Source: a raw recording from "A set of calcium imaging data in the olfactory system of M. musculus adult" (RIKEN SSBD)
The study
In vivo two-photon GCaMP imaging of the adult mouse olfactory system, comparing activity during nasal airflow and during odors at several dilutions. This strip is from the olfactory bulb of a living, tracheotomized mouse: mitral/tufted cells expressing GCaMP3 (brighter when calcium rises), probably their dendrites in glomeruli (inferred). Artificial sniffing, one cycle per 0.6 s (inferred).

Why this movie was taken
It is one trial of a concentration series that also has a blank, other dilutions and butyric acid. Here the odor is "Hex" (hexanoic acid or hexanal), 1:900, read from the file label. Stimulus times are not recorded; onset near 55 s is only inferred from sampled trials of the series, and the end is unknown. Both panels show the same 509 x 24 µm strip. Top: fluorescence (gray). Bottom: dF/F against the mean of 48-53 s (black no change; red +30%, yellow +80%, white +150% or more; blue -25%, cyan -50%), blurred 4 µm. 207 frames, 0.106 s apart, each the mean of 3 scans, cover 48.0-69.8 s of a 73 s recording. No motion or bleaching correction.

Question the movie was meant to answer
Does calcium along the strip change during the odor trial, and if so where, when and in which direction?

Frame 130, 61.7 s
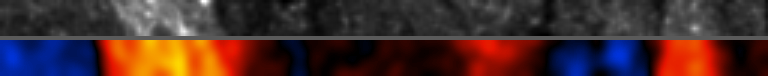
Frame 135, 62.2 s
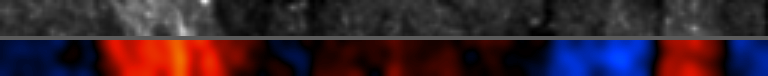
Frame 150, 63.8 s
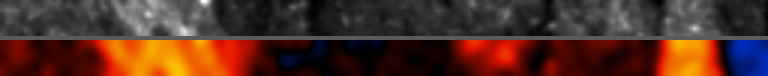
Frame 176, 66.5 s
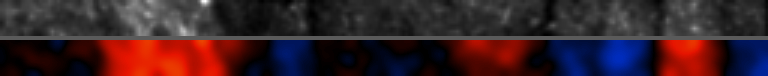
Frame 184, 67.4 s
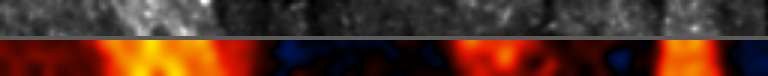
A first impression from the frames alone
Odor excitation collapses, then regrows after a dip of a few sniffs and persists as sniff-locked pulses. Seen: excitation falls quickly from about 61 s, is lowest near 62.3-63.5 s, is back to about +54% in the strongest domain at 63.8 s, then pulses to the end with slow fading. The notes say the blank shows no late excitation and the 1:8100 trial repeats it in the strongest domain. Inference: simple washout of lingering odor should decay steadily, so a dip followed by regrowth needs something more. One possibility is a brief inhibition at odor end, covering a persistent drive and then wearing off. The deepest suppression of the bright patch falls in the same window (about 62.3 s), which suits a shared inhibitory episode. A second odor pulse from the valve or tubing would look alike.

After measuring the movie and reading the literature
Smell signal dips, then returns after odor
When a smell apparently ended, a few of the signal-receiving spots in one mouse's smell centre fell quieter for a sniff or two and then pulsed more strongly again with each sniff for at least six seconds, while most neighbouring spots that had responded did not; the cause, including leftover smell in the nose or tubing, is untested.

Seen, in one mouse: after the odor response collapses at about 61.2-62 s, 8 of 23 excited domain-trials dip and then regrow into sniff-locked pulses; 15 do not, and 0 of 8 domains do in the blank. Untested: why. No odor trace, sensory-terminal signal or pharmacology exists, and trace odor is not excluded.

In Hex 1:900 the strongest domain falls from +171% to +57% at 63.0 s and returns to +86%; the dendrites between patch and middle go +91, +3, +64%; the narrow stretch +135, +66, +94%. These rises exceed anything in baseline, occur in both strip halves and cannot be fitted by a falling curve, which does fit another domain in butyric acid. They survive three averaging windows, raw gray values and the colour panel. Motion, saturation, duplicated frames and sniff rate do not explain them.

It repeats in 3 of 3 other odor trials, but not always in the same place: A, B and C at Hex 1:8100, only C in both butyric acid trials. The narrow stretch does not repeat at 1:8100.

The first reader's shared inhibitory episode fits poorly. Minima run from 62.3 to 63.1 s, and the left domain rises from 61.7 s. A substantial second pulse also fits poorly: a nine-fold weaker odor still suppresses the left domain and excites the right edge, yet neither recurs late.

Timing gives a limited clue. In 3 of 8 regrowing domain-trials (A at both Hex dilutions, C at 1:900) late pulses return to the pre-odor airflow phase with 2.1 to 4.8 times its amplitude. The other 5 do not show it: D is unchanged, B is too small to tell, C at 1:8100 moves away, and C in butyric acid stays about 50 degrees off. The blank's own weak response of A at 55-61 s has airflow phase, so trace odor could mimic even the three.

I infer an animal-side, glomerulus-selective after-response preceded by brief unresponsiveness (about 45%), with trace odor meeting recovering receptors close behind (35%). Glutamate imaging elsewhere shows M/T suppression mostly mirrors reduced input, which favours the periphery over bulb inhibition for the dip.

The nearest paper opened, PMC6768483, reports odor-removal responses in sensory terminals. Persistent post-odor mitral activity is known from papers I could see only as references. What may be new is the dip before regrowth; the likely source paper and the afterimage paper could not be opened.

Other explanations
1. Trace odor in line or mucus meeting recovering, adapted OSNs: about 35%. For: both odorants plausibly sticky; the blank's 55-61 s event looks like contamination or a valve effect; needs no bulb inhibition; 3 of 8 regrowths are in C, which responds to both odors. Against: L and R do not follow the Hex pattern; the regrowing set changes with dilution; C in butyric acid 1:300 keeps rising to the movie's end.
2. Substantial second odor pulse or valve rebound: about 8%. Against: no repeat of L suppression or R/P excitation, gradual regrowth over 2-4 sniffs, only 8 of 23 excited domain-trials, none in the blank.
3. One strip-wide inhibitory episode: about 10%. For: B -25% at 62.3 s and R -41% at 63.1 s. Against: minima spread 0.8 s; L rises from 61.7 s; D regrows while A and R still fall.
4. Motion, focus, bleaching, saturation, averaging or display: under 2%.
Not separable here: OSN adaptation, terminal depression and glomerulus-specific inhibition. The percentages are judgments.

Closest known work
Nearest opened: PMC6768483, OSN glomeruli of the mouse lateral bulb responding when odor is removed, with airflow and vacuum controls; no off responses in the dorsal bulb. Same: post-odor glomerular activity, there already at sensory input. Differs: it includes glomeruli other than those active during odor; no dip followed by regrowth in the passages read. 
PMC8059884 (opened): glutamate onto M/T dendrites can return slowly after offset; M/T suppression nearly always accompanies reduced glutamate, favouring an input origin of the dip.
PMC4219419 (opened): occasional mitral off responses, none detected in tufted cells.
PMC3578271 (opened): OFF responses and rebound of odor-inhibited juxtaglomerular cells; resembles L's overshoot.
PMC3610170 (opened): apparent offset responses from sniff bursts; sniff rate is constant here.
PMC6397952 (opened): M/T cells reporting concentration decrements.
PMC5719977, PMC8127944, PMC4585128, PMC12044044 (opened): passages read do not describe this.
Likely nearer but not opened: PMC3761593 (Patterson 2013, odor afterimage; a check not available) and Matsumoto 2009 (persistent mitral discharge; reference only).
Left as possibly new: the dip before regrowth, in some glomeruli only.

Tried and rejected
Monotone washout: rejected for A, C, D (1:900) and A, B (1:8100); works for M in butyric acid. Strip-wide inhibition: against by timing. Strong second pulse: against by L, R and P. General return to airflow phase: rejected, 3 of 8. Motion (at most 0.2 px), duplicated frames, saturation, sniff-rate change: rejected. Processing: the A, C and D result holds with averaging windows of 0.8, 1.2 and 1.8 s, in raw gray values without gamma inversion, and in the colour panel (rise/null A 9-20, C 8-19, D 3.6-10.5); clipping in A is 0.4%. Averaging 3 scans (0.106 s) cannot create a multi-sniff dip, though it limits phase precision. The excerpt ends at 69.8 of 73 s, so the end of the late phase is unseen. Comparing absolute brightness across movies: abandoned, scaling differs.

